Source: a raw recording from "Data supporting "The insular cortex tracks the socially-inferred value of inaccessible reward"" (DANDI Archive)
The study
Male mice learned that a cue predicts a chocolate milkshake. They then got the cue with the reward out of reach while three, one or no other mice could get it, or with the reward free to all. Each session was followed by innocuous and painful stimuli. The authors ask how the insula represents a reward only others can reach, and whether exclusion changes responses to pain.

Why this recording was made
It is one of many, collected to compare conditions, and was not chosen for its content. This is a tone-only control: the cue plays but no mouse can reach the milkshake. Awake wild-type C57BL/6J male Cage20-M3, highest rank in its cage. A head-mounted one-photon miniscope images anterior insular cortex through a GRIN lens; GCaMP7f brightens when neurons are active. Left: fluorescence. Right: dF/F of the same field against each pixel's 25th percentile in this clip, -4.3% (black) to +36.7% (white). The clip is 59.7 s (200 frames, about 0.3 s apart, each averaging 3 raw frames), from 31.3 min into 58 min. Cue times and scale are unknown. The stored movie was motion-corrected and apparently spatially filtered, so dF/F is only relative and dark halos may be artefacts.
Question for this movie: which parts of the field change in brightness, when, and do they change together or separately?

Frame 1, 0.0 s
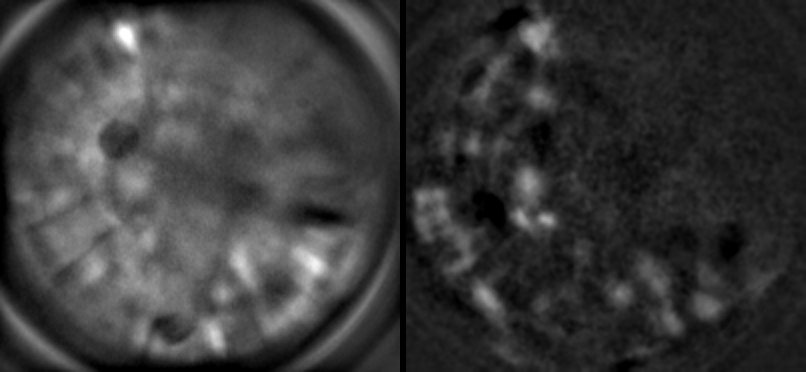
The anterior insula is a cortical area that, in other work, handles emotional and social signals, with interoception and pain weighted toward the posterior insula (PMC10983634); this session asks what its neurons do when a reward-predicting cue sounds but no mouse can reach the milkshake. When a neuron here fires, calcium enters through voltage-gated channels and binds GCaMP7f, which brightens quickly and fades as calcium is cleared. In other work that fade can be fast (half-decay about 0.28 s in fly visual neurons, PMC10060165), but how long it takes in these cells has to be read from the movie. Each bright patch therefore reports recent spiking, and one-photon light blends cell bodies with out-of-focus dendrites and neighbouring cells. The dark streaks and round shadows in the raw fluorescence are probably blood vessels, where haemoglobin absorbs light.

At the start the network is sparsely active. A scattered subset of neurons sits above its own low baseline: one near the rim, at the brightest resting cell, a cluster of three spots in the interior, a broader patch at the adjacent lens edge, and several weaker spots among the bright cells on the opposite side. A large part of the field stays near baseline, either because cells there are silent or because few labelled cells are in focus. The dark hollows beside active spots may be filtering artefacts, so they are not evidence of inhibition. One frame cannot show whether these cells fired together, and cue timing is unknown.

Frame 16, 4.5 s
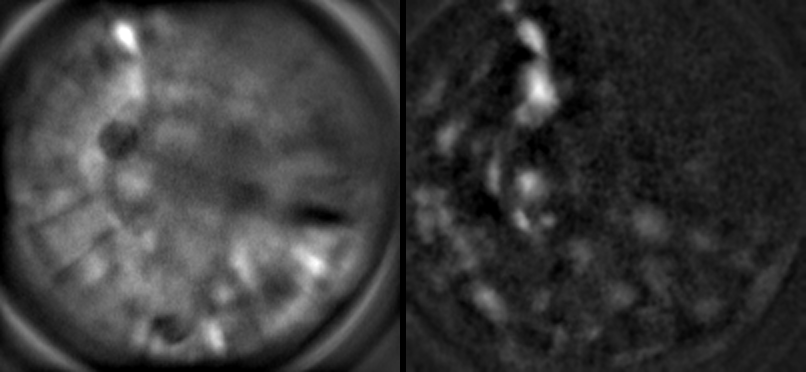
Anterior insular neurons are taking turns rather than firing as one population. The rim neuron surges by 0.6 s, stays high to about 2.4 s, then dims over the next seconds. Its core is too bright to measure at the top, but its edge also stays almost level for about two seconds, so repeated spiking is likely, although slow loss of the calcium signal could help.

A neighbouring patch deeper in the field stays weak until about 2.7 s, then climbs steeply to 4.5 s as the rim neuron fades. That order could be a handover between connected cells, but independent inputs would look the same. A thin arc near the round shadow brightens alongside the patch from about 3.3 s. The shadow beside it shifts by only a small fraction of a cell's width, so the arc is more likely a neuron's process than tissue movement.

In the interior cluster, the largest spot peaks early and slowly declines, while one small neighbour dims sooner. Across the field, one patch rises around 2.4 s as others weaken. Without cue times, none of this can be tied to the tone.

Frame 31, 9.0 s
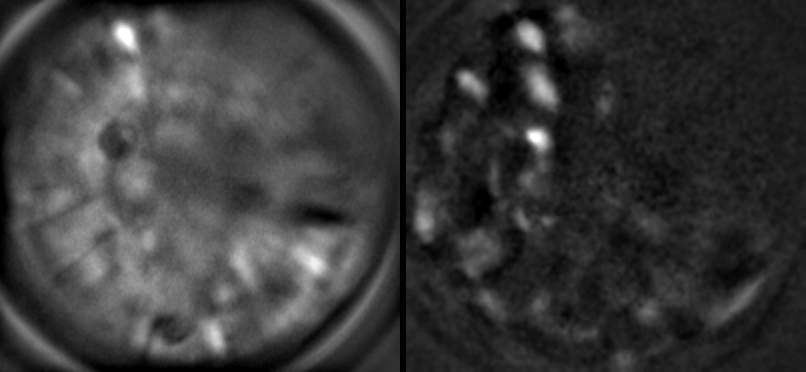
Anterior insular neurons keep changing which small group is active, and some activity now overlaps. A compact cell at the inner edge of the round shadow emerges by 6.0 s and climbs in two steps, pausing near 7.5 s, to its brightest by 9.0 s. A rise this slow and stepped suggests calcium accumulating over repeated spikes rather than one brief burst. It also appears in the raw fluorescence against the shadow's dark background, which probably exaggerates its relative change.

The deeper patch dips and then surges again near 7.2 s, so it too fires more than once, before dimming modestly. The rim neuron, which had kept fading, rekindles by 8.4 s while that patch is still bright, weakening the simple handover I suggested. A cell on the rim neuron's outer side flashes near 5.4 s and returns more strongly at 8.4 s, and a lens-edge patch strengthens by 9.0 s: perhaps shared input, perhaps coincidence.

The interior cluster fades meanwhile. The thin arc fades with it rather than with the deeper patch, so their earlier pairing was probably incidental. Much of the field remains near baseline, so this is no population-wide burst.

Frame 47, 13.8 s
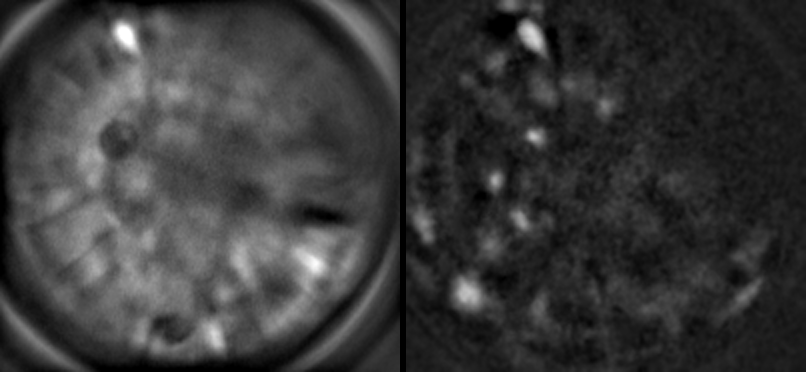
Anterior insular neurons again hand activity between small groups, and cells that overlapped at 9.0 s now separate. The rim neuron peaks near 10.5 s and is still strong at 13.8 s. Its core looks flat until about 12.5 s only because it is too bright to measure; its edge already declines after 10.5 s, so this is a burst with a slow fade rather than proof of sustained firing. Over the same seconds the deeper patch fades steadily, and the shadow-edge cell declines more slowly after about 11 s, so their overlap was not lasting coupling.

New activity arises independently. An isolated inner cell, rising since about 8.4 s, peaks near 10.8 s. Where the thin arc lay, a compact spot emerges by 11.4 s and persists, so the arc may have included part of this cell. A patch near the lens edge builds gradually, becoming brightest at 13.8 s.

As the rim neuron's outer neighbour fades, a faint diffuse band briefly stretches from it toward the shadow-edge cell, strongest around 12–13 s. It brightens by less than a tenth and the tissue hardly shifts, so out-of-focus dendrites are the likelier source, though a vessel change cannot be ruled out.

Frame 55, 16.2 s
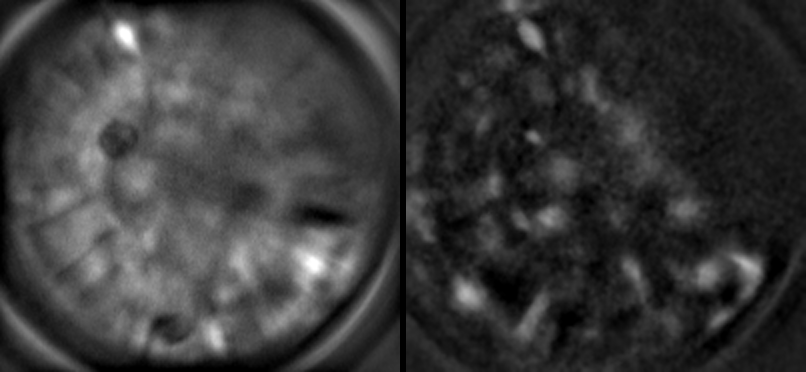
Anterior insular activity becomes more widespread, with several sites brightening within about two seconds while earlier ones fade. An interior cell, at the site of the small cluster spot that had dimmed early, brightens from about 14 s, peaks around 15.3–15.6 s and weakens by 16.2 s; its inner neighbour rises more slowly from about 15.0 s. On the opposite side, a rounded patch beside the brightest of the bright resting cells builds from 14.7 s, and a more central cell follows, clear by 15.9 s. These staggered rises suggest partly shared recruitment, not one synchronous volley. The rim neuron and shadow-edge cell decline meanwhile, and the lens-edge patch dims only modestly.

Elongated signals join in: a curved strip at the lens margin nearly doubles between 15.0 and 16.2 s, and a diffuse diagonal band strengthens over the same period. The site beside the rim neuron that had lain below its own baseline starts to brighten at 15.9 s. Each grows in place with little measurable tissue shift, so dendrites and out-of-focus cells are the likelier sources, while a vessel change remains possible for the diffuse band. The compact, rounded sites are still the stronger candidates for single neurons.

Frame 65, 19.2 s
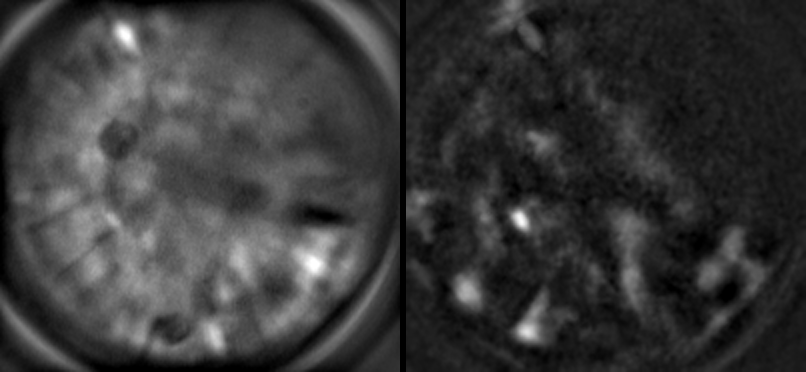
Activity in the anterior insula narrows onto a few sites, which still change separately. Within the interior pair, the broader cell fades by about 17.7 s, while its small, compact neighbour climbs steadily and nears the top of the range by 19.2 s. It also stands out in raw fluorescence, so it is a strong candidate for a neuron firing repeatedly enough for calcium to keep accumulating. Their opposite courses argue against simple shared drive or light spillover.

A wedge near the lower lens edge strengthens over the same period, mainly at its base, while the older lens-edge patch brightens slightly and then dims. The cell beside the rim neuron that began to brighten at 15.9 s peaks near 17.4 s as the rim neuron declines. The rounded patch among the bright resting cells fades a little, though a lobe beside it emerges.

One streak near the centre, compact at 17.1 s, lengthens into a diffuse column by 18.6 s. The dark band across the central raw field changes by no more than a few per cent meanwhile, so dendrites of an out-of-focus neuron, or several overlapping cells, are more likely than a vessel or focus change.

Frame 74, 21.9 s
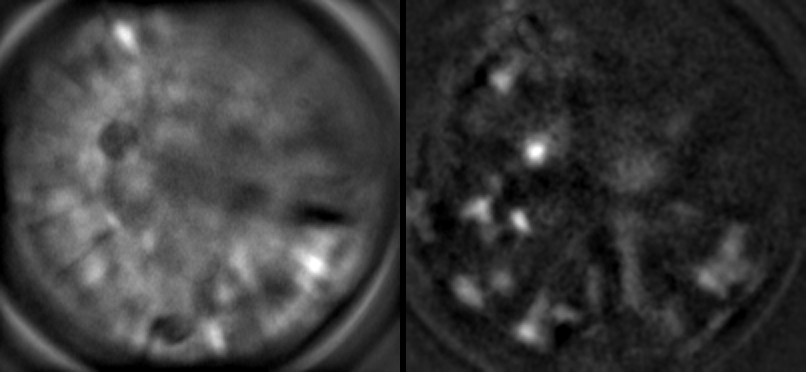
Anterior insular activity shifts again through staggered, cell-by-cell recruitment. A new cell, lying between the compact interior cell and the lens edge and so on the far side from its earlier broader partner, jumps from about 19.2 s and peaks around 21.0 s, while the compact cell slowly dims. Both stay active, so this is no evidence that one inhibits the other.

A patch between the rim neuron and the round shadow switches on by 20.4 s, while the rim neuron itself keeps fading. At the shadow's edge, a second cell, about one cell diameter from the one active at 9.0 s, brightens from about 19 s and then jumps to the top of the range by 21.6 s, as the first site lingers weakly. That acceleration suggests a burst of spikes added to weaker activity. Across the field, an isolated cell begins to rise at about 21 s.

The wedge and lens-edge patch weaken only modestly. The diagonal band and lens-margin strip continue an earlier fade, whereas the central column brightens until 20.4 s before dropping, so they do not share one focus or vessel change. The column's drop is quicker than most fades here, and a brief slight movement may contribute to it.

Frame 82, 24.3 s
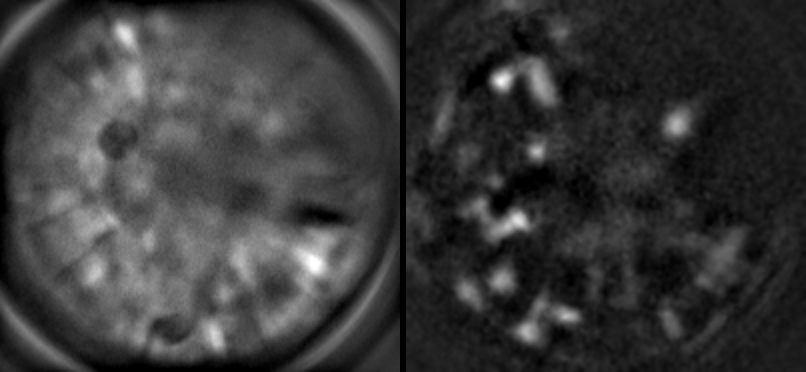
Anterior insular neurons recruit a new set of sites in sequence while the second shadow-edge cell decays. That cell loses about a third of its signal over two seconds, consistent with calcium clearance once its burst ends, perhaps slowed by residual spiking.

The isolated cell on the otherwise quiet opposite side, already rising at 21.9 s, is still climbing at 24.3 s. An elongated patch inward of the rim neuron starts about a second later, emerging by 22.8 s and levelling off around 23.4–24.0 s; it lies where the earlier deeper patch did and is probably that patch active again. Their onsets are close but not simultaneous, so shared input is possible and chance equally so. Beside the elongated patch, the site that switched on at 20.4 s first dims, then jumps between 23.1 and 24.0 s, so the two neighbours follow separate courses.

In the interior, the outer cell that peaked at 21.0 s weakens as the compact cell rebrightens slightly and a new lobe jumps into view between them at 23.4–24.0 s, probably a third cell or a process. The central column keeps fading. A thin streak builds at the lens margin and then holds; it could be a process near the rim, but its source is unclear.

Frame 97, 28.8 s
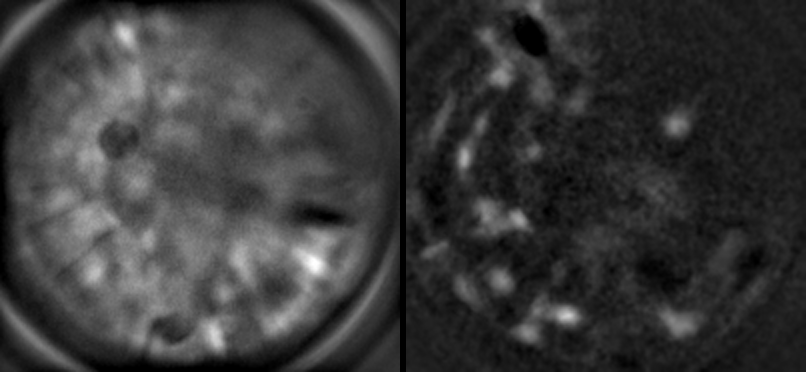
Activity in the anterior insula mostly subsides as earlier sites fade at overlapping but different rates. The elongated patch, its compact neighbour and the isolated cell across the field dim gradually over about four seconds. Tapering spikes could do this, but so could slow clearance of calcium from the indicator after a single burst, and brightness alone cannot separate them. The second shadow-edge cell fades too, while the interior group loses its peak but keeps a broad side lobe.

A few sites run against this decline. On the outer side of the round shadow, a faint patch sharpens by 25.8 s and climbs through 28.8 s, when a thin extension appears; the shadow itself hardly shifts, so this is probably a neuron with a dendrite. Two lens-edge sites jump at about 25–26 s, one beyond the rim neuron. A spot beside the lower wedge stays bright, and a patch near the opposite lens edge builds from 27.3 s.

The rim neuron's site drops below its own baseline by about 27 s. It has declined smoothly since its last burst and was bright for much of the time its 25th-percentile reference covers, so the hollow most simply marks its resting level; inhibition is not shown. A separate inner hollow refills by 27.3 s.

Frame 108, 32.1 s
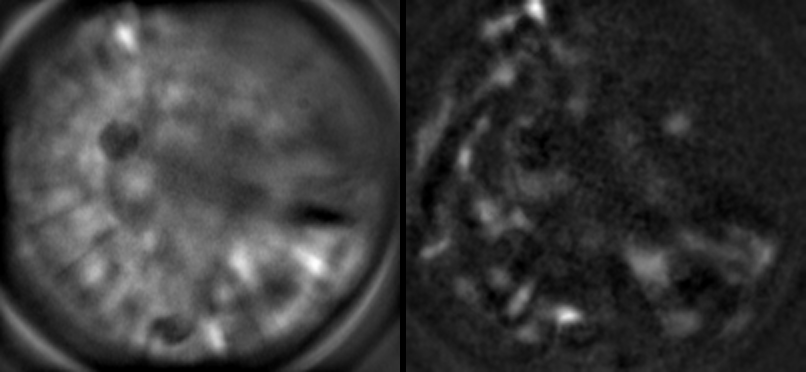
Anterior insular neurons shift activity to a new site among the bright resting cells while older ones wane. A broad patch there starts diffuse at 30.3–30.6 s, condenses by 31.5 s and then eases only slightly by 32.1 s. It also brightens in raw fluorescence, so a neuron with proximal dendrites, or several overlapping cells, probably fired a burst. Meanwhile the isolated cell and the interior group fade, whereas the spot beside the lower wedge stays bright, showing separate time courses.

Near the rim, the rim neuron's outer neighbour jumps by 30.3 s and a spot farther out at the lens edge by 31.5 s. The rim neuron's deep hollow persists to about 30.0 s and refills by 30.9 s, but the site rises only just above its baseline. Weak firing or light from the two active neighbours would explain that.

On the opposite side, a hollow on the outer flank of the brightest resting cell fills by 32.1 s as a strip at the lens margin strengthens; this strip was also active near 16.5 s, so it has probably fired again. The tissue moves by far less than a cell's width, so displacement explains little of this. A short streak appearing only at 32.1 s remains unassigned.

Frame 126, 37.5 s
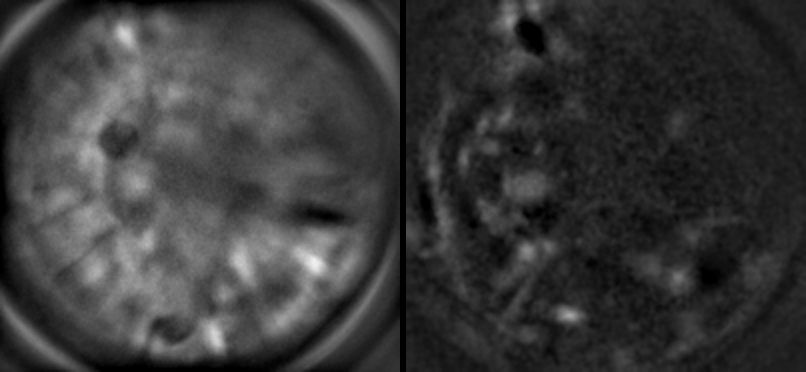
Anterior insular activity moves to a rounded cell just beyond the round shadow, then largely subsides across the field. That cell, faint at 32.1 s, jumps by 33.0 s over a neuron already bright in raw fluorescence, holds to 33.9 s, then dims slowly and is still visible at 37.5 s. It lies where the largest spot of the first interior cluster was, so the same neuron has probably fired again after a long pause. The fast rise suggests a burst; the long tail may be tapering spikes or slow calcium clearance. A compact spot at the shadow's edge, at the site of the second shadow-edge cell, rises with it but fades by about 36 s, so any shared drive was brief.

The patch at the lens edge near the bright resting cells peaks at 33.3 s as the broad patch already weakens, and then both fade; a compact spot beside the broad patch appears by 33.0 s and outlasts its peak. The rim neuron's outer neighbour flares again near 35.4 s. The spot beside the lower wedge dims only late, as two interior sites light up at 37.5 s.

The rim neuron's site sinks back below its baseline by 36–37 s, after its small rise at 30.9 s: a return to rest. A hollow also opens by 32.4 s on the inner flank of the brightest resting cell on the opposite side, not the outer flank that had just filled. That place carried signal near 16 s, so it may simply have fallen silent, with filtering around the new neighbouring spot deepening it.

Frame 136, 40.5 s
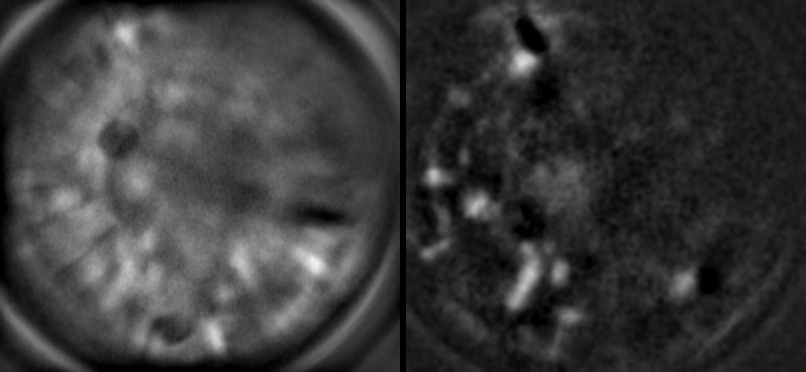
Anterior insular neurons recruit another set of sites, staggered over about two seconds, as the rounded cell beyond the round shadow and the spot beside the lower wedge fade. A compact cell among the radial dark streaks, at or next to the one that peaked at 21.0 s, rises from about 37.8 s and holds from about 39.0 s. It also stands out in raw fluorescence, so repeated firing is likely. The main interior site lit at 37.5 s peaks near 38.7 s and fades, while an adjoining cell with a bright outward streak climbs to 40.5 s. Its streak grows in place, so a dendrite or a second overlapping cell is likelier than tissue movement. Its compact neighbour appears by 38.4 s and peaks around 39.6 s.

A patch inward of the rim neuron jumps between 38.7 and 39.3 s while the rim neuron's hollow persists, so it is a separate cell. A spot beside the other hollow stays moderately bright.

At the lens margin, two sites fire anew rather than being left over from the fading strip: a hooked streak jumps at about 38.7 s, and a compact spot doubles between 39.3 and 40.5 s. A diffuse glow deeper in the field by 40.5 s probably comes from out-of-focus activity.

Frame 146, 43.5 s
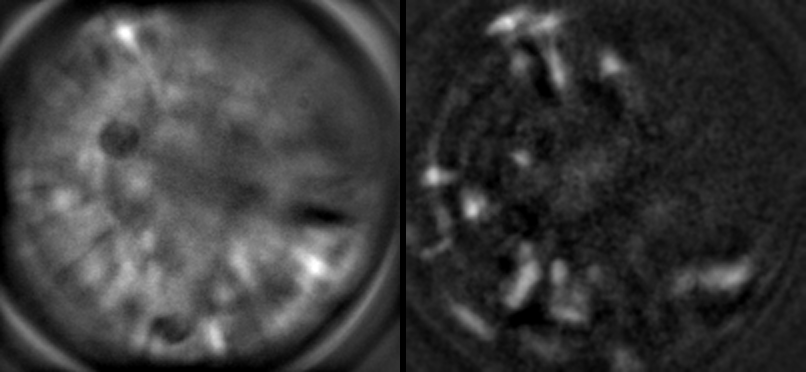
Some anterior insular cells keep signalling steadily while new ones switch on at opposite edges of the field. Beside the rim neuron, the inward patch fades from about 40.5 s as two outer spots and a thin inward streak strengthen, mostly between 41.7 and 43.5 s, and the rim neuron's own site starts to lift out of its hollow by 43.5 s. On the opposite side, the inner spot dims while an outer one grows from 42 s beside the brightest resting cell; the hollow there fills, and by 43.5 s a band spans the flank of that cell, whose own signal changes only a few per cent. Renewed firing of neighbouring cells, with a dendrite as the streak, is the likeliest reading. A focus or magnification change fits poorly, since structures across the field move by only a small fraction of a cell's width.

Two compact sites also begin firing. One lies at the round shadow's lower edge, apart from both earlier shadow-edge cells, and peaks near 42.6 s; an isolated one inward of the rim climbs from 42.6 s. Their onsets come within about a second, which could be shared input or chance. The cell among the radial streaks and a lens-edge spot stay active, while the central glow wanes.

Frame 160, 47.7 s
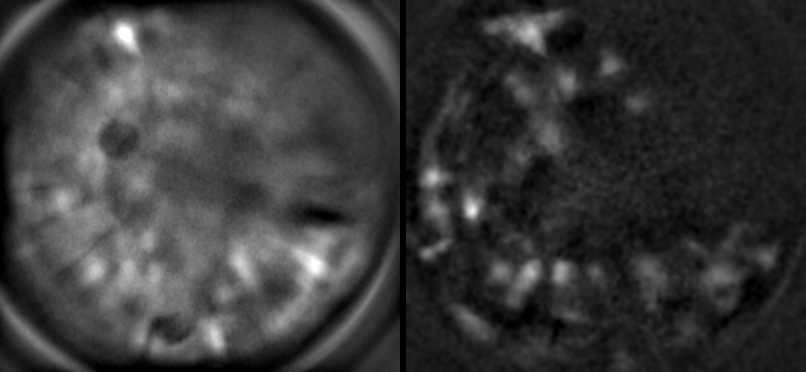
The rim neuron of the anterior insula fires strongly again, while a few compact cells keep a steady signal. From its hollow, the rim neuron climbs to near the top of the range by 45.9 s and then begins to fade, as the outer spots beside it and the inward streak weaken. The slow rise, over about three seconds, suggests accumulating calcium from repeated spikes. A parallel streak appears by 45.6 s, peaks near 46 s and fades more slowly. That abrupt onset with a gradual decline is what a second dendrite or cell would give; the dark flank between the streaks is probably filtering around bright signal.

Beside the brightest resting cell on the opposite side, the band condenses and peaks near 45.0 s with a hollow beside it. It then fades, and by 47.7 s new sites around it rise, so the breaking up reflects other cells joining rather than one source shifting.

The cell among the radial streaks stays bright throughout, suggesting sustained spiking or slow clearance. A weaker companion to the isolated cell emerges by 45.0 s, a second lens-edge spot strengthens from about 45 s, and an interior site is clear in both signals by 47.7 s. Their staggered onsets again favour separate recruitment, while the cell near the round shadow wanes.

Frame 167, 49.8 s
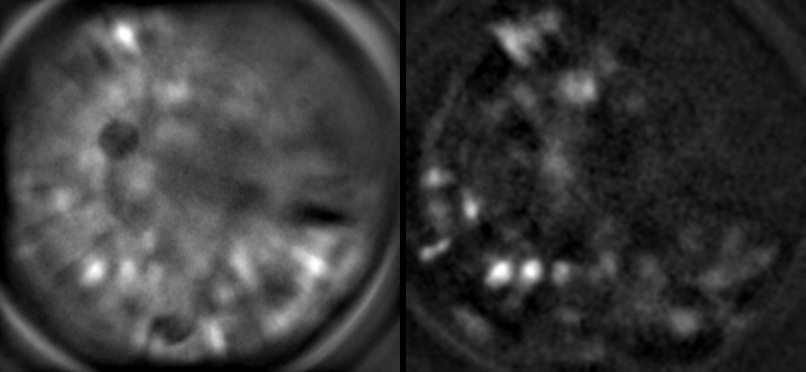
Anterior insular activity concentrates in two neighbouring interior cells while others wane. The outer one climbs from weak at 47.7 s to near the top of the range by 49.2 s and clearly brightens in raw fluorescence. The middle cell, already moderately bright since about 39 s, rises with it, and both hold to 49.8 s. Their shared rise could reflect common input, but light spillover may contribute. The third cell in the row, also active since about 39 s, dims after about 48.6 s, so the group is not one unit.

Inward of the rim neuron, a compact patch strengthens mainly between 48.0 and 49.2 s as the isolated cell and its companion fade. A hooked streak at the lens margin jumps again by 48.0 s. A rounded spot near the lower lens edge emerges by 48.3 s, peaks near 49.2 s and then weakens. The cell among the radial streaks slowly dims, as tapering spikes or slow clearance would produce.

A diffuse diagonal streak beside the round shadow lengthens by 48.6 s, then becomes a deeper, broader glow that brightens through 49.8 s. The rim neuron is only fading from its earlier burst, so nothing nearby points to a shift of the tissue; out-of-focus dendrites or cells are the likelier source, with a vessel change possible.

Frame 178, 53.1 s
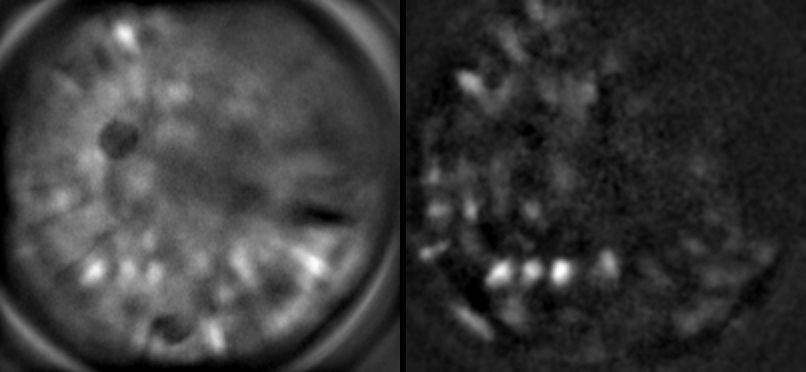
Activity passes along the interior row of anterior insular neurons without moving them as a block. The third cell, which had dimmed, climbs again from about 50 s in small steps and reaches the top of the range by 53.1 s, while the middle cell slowly weakens and the outer one remains bright. The third cell also brightens in raw fluorescence, so renewed repeated firing is likely. The opposite courses of the middle and third cells make light spillover a poor explanation for the row as a whole. A weaker fourth site farther along becomes distinct by 53.1 s, and a small spot deeper in the field emerges gradually from 51.6 s.

The patch inward of the rim neuron fades slowly after about 51 s. A compact site on the rim neuron's outer side jumps between 52.2 and 52.8 s. It lies where a cell fired near 5.4 and 8.4 s, so the same neuron has probably fired again after a long silence. A strip at the lens margin also brightens from about 51.6 s; its dark flank may only be filtering, and a process there is more likely than tissue movement. The deep glow had largely faded by about 51 s.

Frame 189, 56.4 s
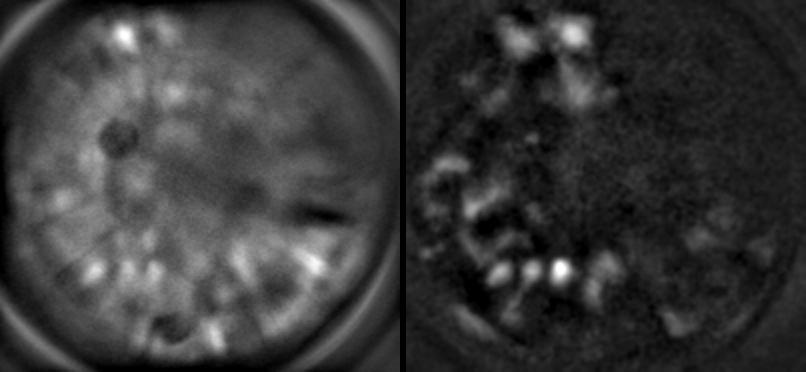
Anterior insular neurons drop part of the interior row while recruiting cells beside and at the rim neuron. The row's outer cell dims and the middle one weakens, but the third peaks near 55 s and stays at or near the top of the range, so firing lasted longest in one cell while its neighbours tapered. The fourth site develops a second lobe abruptly by 54.6 s, perhaps an adjacent cell or a dendrite.

The rim neuron's neighbour builds gradually from about 53.7 s and is brightest at 56.4 s. It also emerges in raw fluorescence, favouring accumulating calcium from repeated spikes. A patch inward of it condenses over the same seconds, where a cell was active at 49 s.

An oblique patch near the round shadow rises steeply from 53.4 s, reaching the cell among the radial streaks at its outer end, and a streak at the distant lens edge follows by 54.6 s; both then fade over seconds. The rim neuron's flank joins by about 54.9 s, and from 55.5 s signal rises at the rim neuron itself. The close timing could be shared input or chance. The steep rises and slow fades fit calcium in cells and processes better than brief tissue movement, which would reverse as quickly as it came. A curved band near the lens edge follows only after 55 s.

